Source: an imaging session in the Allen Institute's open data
# Some somatostatin cells in visual cortex answer a familiar picture more strongly the second time

A mouse sits still while photographs it has known for weeks flash on a screen. When one photograph replaces another, the first flash is the informative one, and a cortical neuron might be expected to answer it best. Five of the six somatostatin (Sst) interneurons recorded here gave a larger calcium signal to the second flash. In two of them the growth was more than leftover calcium could explain, and in one the response nearly doubled.

That cell held another surprise. It ignored one photograph for most of the hour, yet answered it vigorously whenever the eye rested a few degrees to one side. Across the five cells, the name of the picture explained only 6 to 40% of the variation in response from flash to flash. Their activity also depended on what had just been shown, where the eye pointed and how aroused the mouse was. The sixth cell ignored the photographs almost entirely and burst at two moments of a film.

## The cells and the experiment

Other work has established the place of Sst cells in the cortical circuit. They collect excitation from nearby pyramidal neurons and return inhibition, largely onto dendrites. Their excitatory inputs facilitate, growing stronger with repeated use (Stachniak et al., 2023). They favour strong stimuli, and they inhibit, and are inhibited by, the interneurons that express vasoactive intestinal peptide, or VIP (Millman et al., 2020).

The six cells, called A to F here, lay 275 µm deep in primary visual cortex, probably in lower layer 2/3, of a 170-day-old male mouse, head-fixed on a running disc. They carried the calcium indicator GCaMP6f and were imaged 31 times a second with a two-photon microscope. The mouse had met the same eight photographs in 34 earlier sessions, in which it was trained to lick when the picture changed. This was its first session of passive viewing, with no spout and no reward. It ran for only 3% of the main hour.

Each picture appeared for 250 ms, followed by 500 ms of grey, and was repeated for a run of at least ten flashes before another took over. There were 353 changes, and 195 flashes were left out. Five minutes of grey came before and after this hour, and ten showings of a 30-second film ended the session.

A "response" below is the rise in fluorescence after a flash, as a percentage of the resting level, with the fading tail of the previous response removed. Most of that resting level is background, so the percentages understate the change within a cell. The "neuropil" is the mesh of labelled fibres around the cell bodies, here presumably mostly Sst axons and dendrites.

## Five cells fall quiet when there is nothing to see

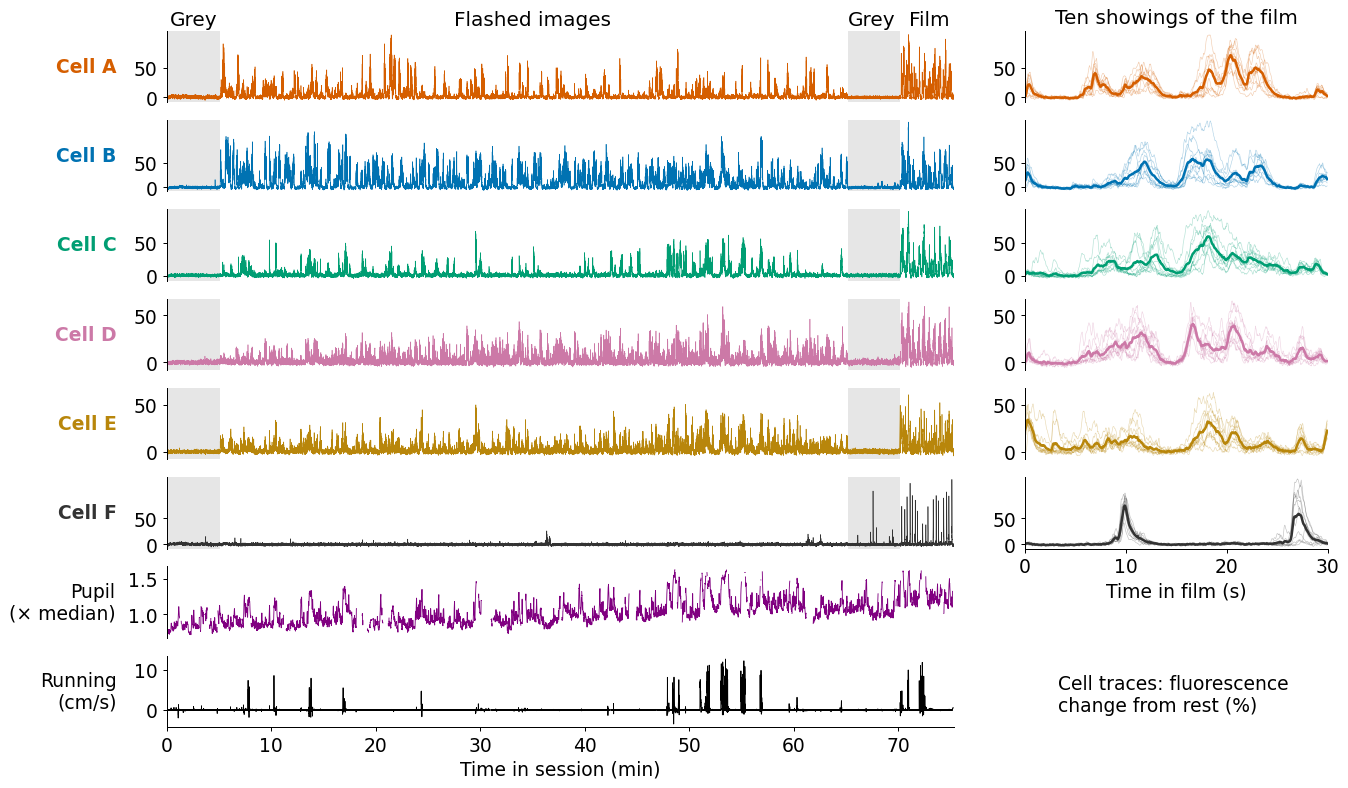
Cells A to E switched on with the pictures and off with the grey. Together they produced 3,898 detectable calcium events during the hour of flashes and just one in ten minutes of grey screen. Of the events during that hour, 99.6% fell between 50 and 300 ms after a flash began. Fluorescence started to rise at 60 to 80 ms and was halfway to its peak by 100 to 130 ms.

Mean responses ranged from 5.5% in cell C to 17% in cell B, several times those of the surrounding neuropil. Every cell responded at least slightly to all eight pictures, and none was suppressed by any of them on average. Preferences were nevertheless clear. Cell A gave 27% to its best picture and less than 9% to each of the others, whereas cell E ranged only from 3 to 9%.

These cells presumably supply inhibition in pulses tied to the stimulus, as expected if they need many pyramidal cells to be active together. Their quiet on grey need not be true silence. Imaging of this kind misses most isolated spikes even in pyramidal cells (Huang et al., 2021), so slow background firing, and any suppression of it, could have gone unseen.

## The second flash outdoes the first

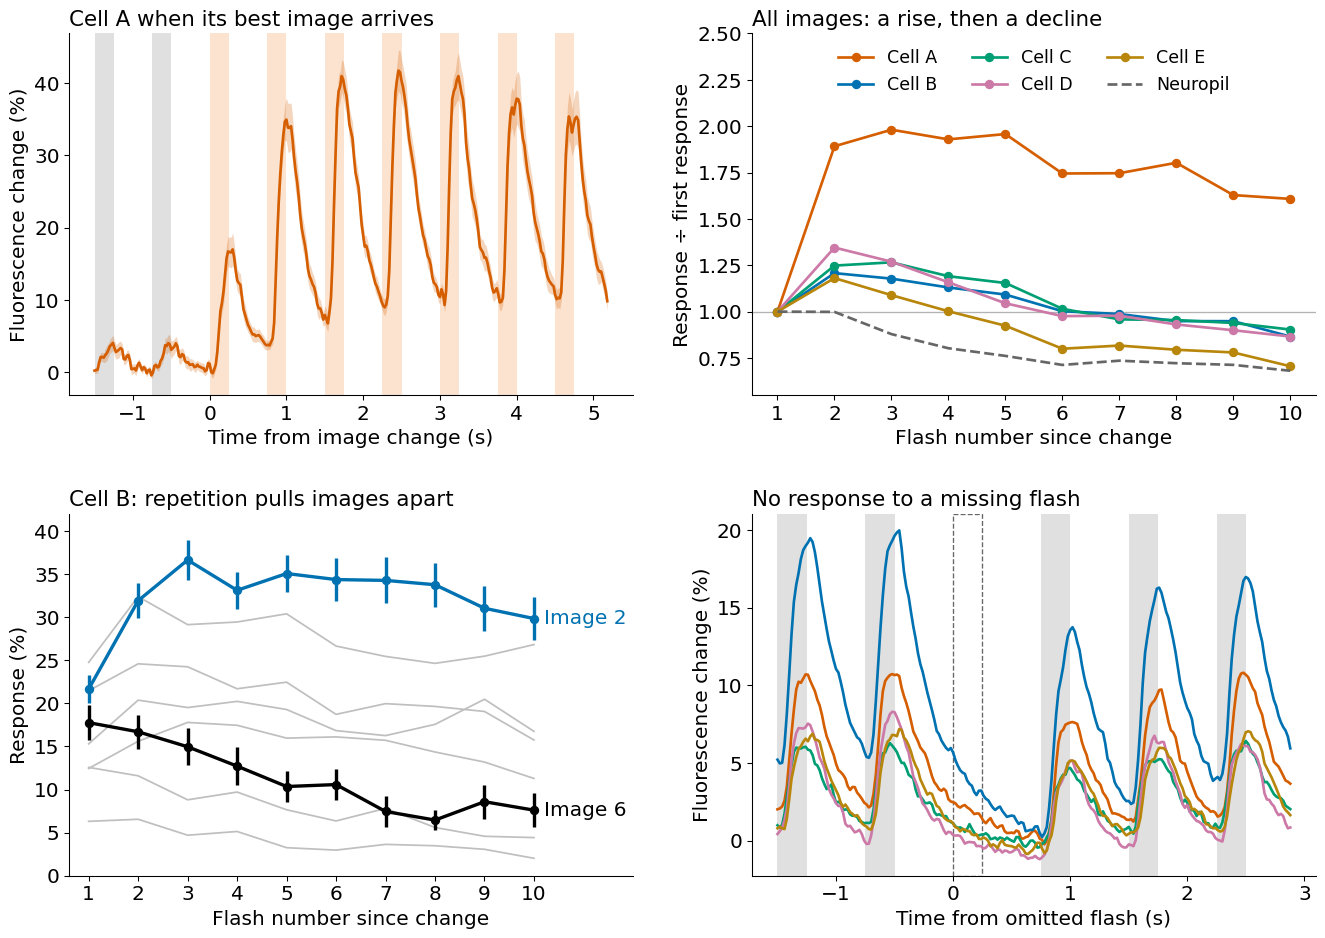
Over 331 changes with an intact second flash, the second response was 1.88 times the first in cell A (95% interval 1.69 to 2.08). It was 1.20 to 1.37 times the first in cells B to E. All five increases were well beyond chance, and each was present early, midway and late in the hour.

The growth was greater for each cell's best picture, at 1.3 to 2.0 times. When cell A's best picture arrived, the cell gave 15% to the first flash and 31% to the second, and the second was the larger on 37 of 41 occasions. The first response to a best picture was also slower in all five cells, reaching half its height 20 to 45 ms later than responses from the fifth flash onwards.

A startle at the change does not explain this. The pupil widened by no more than about 1% on average over the first three flashes, and the growth remained when the mouse was still.

The indicator is a more serious rival, because calcium left from one response can make the next look brighter. Changes away from a picture that had already driven the cell well offer a test, provided the first flash then starts with at least as much leftover calcium as the second. In those cases the second response was still 1.63 times the first in cell A and 1.24 in D. In B and C the ratios fell to 1.06 and 1.13, within chance. Cell E kept a ratio of 1.22 but still began the second flash with more calcium, and at equal starting levels its growth vanished. The indicator may therefore account for much of the growth in B, C and E. The neuropil as a whole showed almost no growth (a ratio of about 1.0), which warns against extending the result to all Sst cells.

For cells A and D, a plausible mechanism is facilitation at the synapses from pyramidal cells. A new picture recruits a different set of inputs, whose synapses start out weak and are primed by the first flash. That would explain both the slow first response and why, in these two cells, activity driven by the previous picture is not a full substitute. It requires the priming to survive half a second of grey, which these data cannot verify. Brief inhibition from VIP cells at the moment of change could give a similar pattern.

## Longer repetition wears responses down, and a gap evokes nothing

After the peak on the second or third flash, adaptation took over. By the tenth flash, six seconds after the second, responses had fallen by about 30 to 40% in cells B to E and by 15% in cell A. The neuropil fell by a similar 25 to 41%.

The balance of growth and decline decided how each cell reported a change. In B to E the new picture drew 14 to 45% more than the last flash of the old one, although the increase in C was within chance. The neuropil gave 46% more. Cell A gave 36% less. Averaged over pictures, it marked a change with a one-flash dip in activity.

Repetition also sharpened preferences in cells B and C. On the first flash, cell B hardly distinguished pictures 2 and 6, giving 22% and 18%. Over the fifth to tenth flashes it gave 33% and 9%. A plausible account is that the pyramidal input adapts for every picture, while facilitation compensates only where the input is strong. A threshold in the cell or the indicator would exaggerate the split. Both depressing and sensitizing Sst cells have been described during sustained stimulation (Heintz et al., 2022). Here the two tendencies appeared within one cell's calcium signal, depending on the picture.

Omitted flashes evoked nothing: no cell produced a detectable event at the expected time in any of the 195 gaps. The returning picture drew 8 to 25% less than it did in uninterrupted runs, reliably so in cells A, B and D. VIP cells are known to ramp up through such gaps when the pictures are familiar (Garrett et al., 2020), and could restrain Sst cells just as the picture returns. Fading facilitation would do the same. The evidence is weak, however. The reduction depends on how leftover fluorescence is counted, and the response of the neuropil changed by less than 10% after a gap.

## A small eye movement changes which cell a picture drives

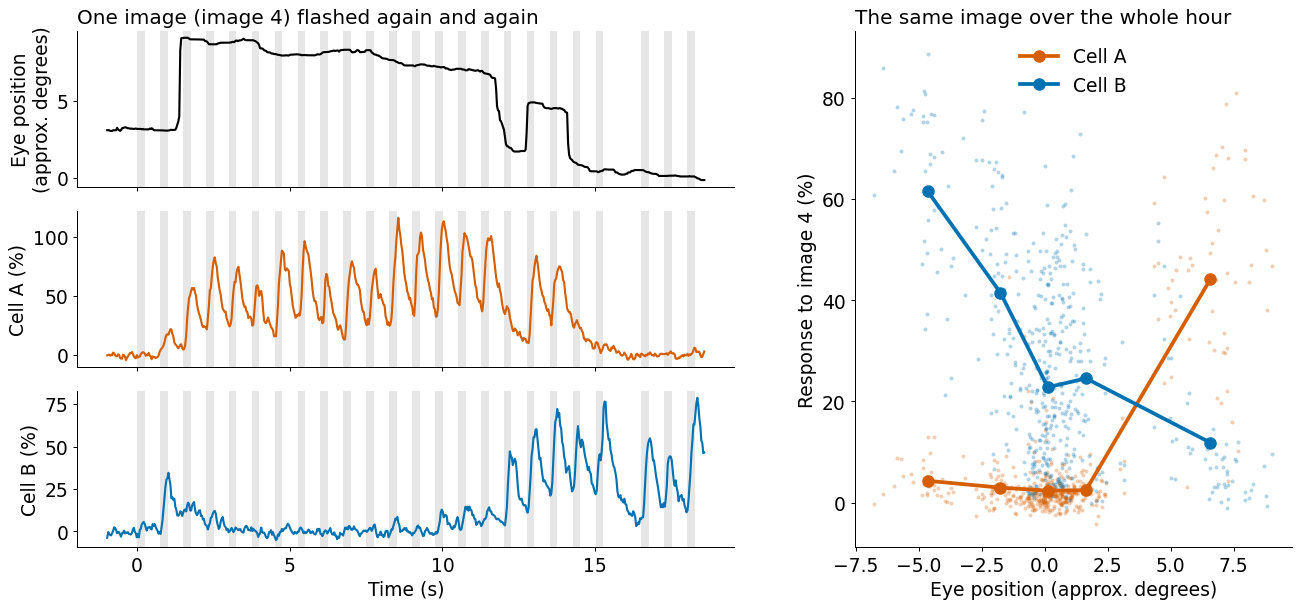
The eye mostly stayed within about 5 degrees of its usual horizontal position, on an approximate scale. Movements of that size were enough to transform responses.

With the eye near its usual position, cell A gave only 2.5% to picture 4. With the eye displaced by roughly 7 degrees to one side it gave 44%, more than it normally gave to its best picture. Cell B went the other way, from 25% down to 12%. The displaced flashes, 56 in all, came from eight separate runs spread over half an hour, and average pupil size was nearly the same in the two positions. In the run illustrated, cell A switches on, off, on and off again as the eye jumps, while the same picture keeps flashing.

The effect was not confined to this striking pair. On 38 occasions the eye shifted by more than about 2 degrees in the middle of a run. Each cell's dependence on eye position, measured at other times, predicted how its response then changed, with correlations of 0.44 to 0.71 across the five cells. Knowing eye position also improved the prediction of held-out responses by 3 to 13 percentage points of variance, beyond picture, repetition, pupil, running and elapsed time. Brain movement is an unlikely cause, because the same eye position raised a cell's response to some pictures and lowered it for others.

The probable mechanism is simply that the picture slides across the receptive field. The unexpected part is how steep the dependence is in cells usually described as pooling over large areas. At least some Sst cells seem to be sensitive to the local layout of a scene, perhaps because they draw on a restricted group of pyramidal cells. Receptive fields were not mapped, so this remains an inference.

## Arousal amplifies the response but has little visible effect on grey

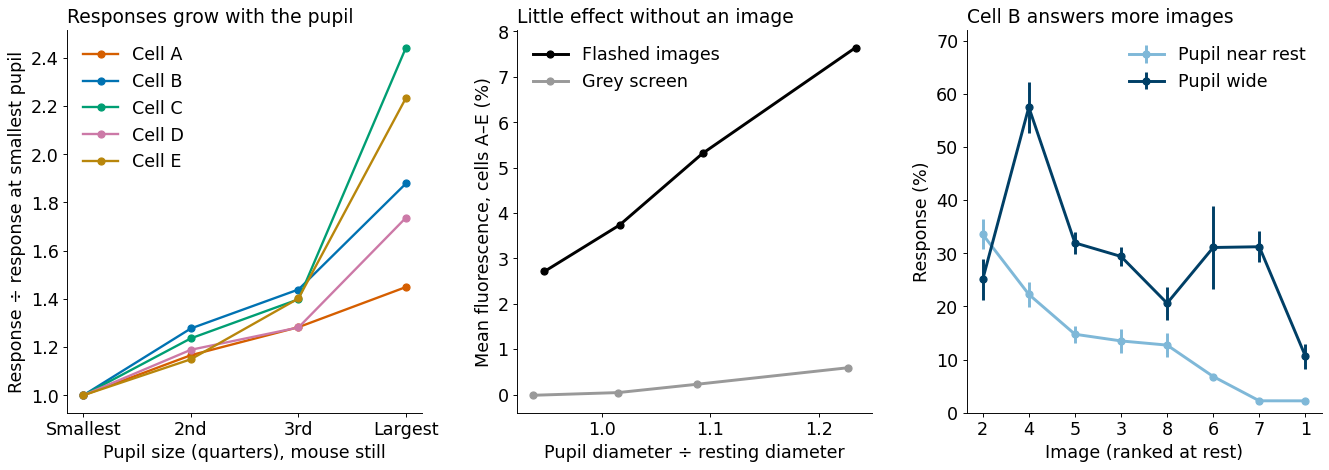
Even with the mouse still, responses followed the pupil. The widest quarter of pupil sizes exceeded the narrowest by about 25% in diameter, and responses to the same picture were 1.4 to 2.4 times larger. The gain was similar, 1.6 to 2.3 times, when the eye was near its usual position.

During the rare bouts of running, responses were 2.1 to 5.2 times their stationary size in cells B to E. Cell A changed little. Once pupil size was known, running added almost nothing to the prediction of responses, and neither did movement of the brain.

Without a picture, arousal did much less. From narrow to wide pupils, the average fluorescence of the five cells rose from 2.7 to 7.6% during the flashes, but only from zero to 0.6% on grey. Other work finds that locomotion raises Sst activity during visual stimulation, and even on a grey screen, though not in darkness (Pakan et al., 2016; Dipoppa et al., 2018). This mouse did not run on grey, so stronger arousal might have done more there.

The amplification does not fit the simplest disinhibition scheme, in which arousal recruits VIP cells and so shuts Sst cells down. More probably, stronger pyramidal drive, perhaps helped by acetylcholine, outweighs any added inhibition. A wider pupil also admits more light, and that contribution cannot be separated here.

At the highest arousal the change was more than a scaling. With the pupil over 25% wider than at rest, cell B's response to its best picture did not grow, while its response to the other seven grew 2.6-fold. Picture 7 went from 2% to 31%. Cells A and C also became less selective overall, though only B did so clearly in both halves of the hour. These episodes often included running and eye shifts, so their cause is mixed. If fluorescence reflects output, such a cell inhibits its targets for a few scenes when the mouse is quiet and for most scenes when it is roused.

## One cell keeps apart from the rest

Cells A to E behaved as a loose group. Their picture preferences were only weakly alike, with a mean correlation of 0.15, but their flash-to-flash fluctuations were shared, at 0.39. Pupil, running and elapsed time accounted for little of that sharing, which remained at 0.31. During the film, shown at the right of the first figure, they rose and fell together in broad waves, with a mean correlation of 0.59 between their average time courses.

Cell F took no part in this. It produced a detectable event on only 17 of 4,604 flashes, and its tiny average response was no larger than that of the neuropil around it. Yet it was clearly a visual neuron. It burst about 10 seconds into the film on all ten showings, reaching 74% on average, and burst strongly again at about 27 seconds on six of them. It was as repeatable as any of the others, with a correlation of 0.74 between showings against their 0.54 to 0.73. It exceeded a fifth of its peak for only 13% of the film, against 44 to 56% for the others, and its time course was unrelated to theirs.

Before the film, its relation to arousal was the reverse of theirs. It had 12 episodes of activity during which the pupil could be measured, several of them close together. The largest, on the grey screen, exceeded 100%. Relative to the surrounding minutes, the median pupil size at those moments lay at the 7th percentile, far lower than chance timing would give. Cell F thus tended to stir during dips in arousal, when the other five were least responsive. Its bursts to the film came whether the pupil was narrow or wide.

One guess is that it belongs to a different Sst subtype, more tightly held down by VIP cells. Another is that it is not an Sst cell, since this mouse line labels a small minority of other neurons (Hu et al., 2013). Either way, an hour of photographs alone would have marked a sharply tuned neuron as unresponsive.

## Slow drift hides whether the cells habituate over the hour

The average response of the five cells in the last twenty minutes was 99% of that in the first twenty. Individual cells did change: A and B fell by 36% and 21%, while C, D and E rose by 37 to 59%.

These changes should not be read as plasticity, nor the steady average as its absence. The two cells that weakened also grew dimmer at rest, and the three that strengthened grew brighter, cell D twofold above its surroundings. That suggests a slowly drifting focal plane. The pupil also widened by about a fifth, and most of the running came late. With the mouse still, the late response was 85% of the early one.

Cells A and B kept their picture preferences, with correlations of 0.88 and 0.85 between the early and late periods. Cells C, D and E appeared not to (0.10 to 0.29). Cell C's preferences were in fact stable, at 0.89, when the mouse was still and the eye near its usual position. The changes in D and E remain unexplained.

## What this suggests about the circuit

Six cells in one mouse cannot give proportions for a cell class, and neither their inputs nor their targets were recorded. They do show that, with no task and no reward, the calcium signal of some Sst cells has a distinct time course after a scene changes. It starts slowly, peaks one or two flashes later and then subsides, with its size depending on arousal and on where the eye points.

One guess at the function is that a cell like A leaves its target dendrites relatively free to respond to the first sight of a scene, reserving its strongest inhibition for the immediate repeats. That cannot be the general rule, since the other four cells and the neuropil already gave more to a new picture than to the one it replaced. Recording spikes from Sst cells together with their pyramidal neighbours would test the idea, and would settle how much of the growth belongs to the neurons and how much to the indicator.

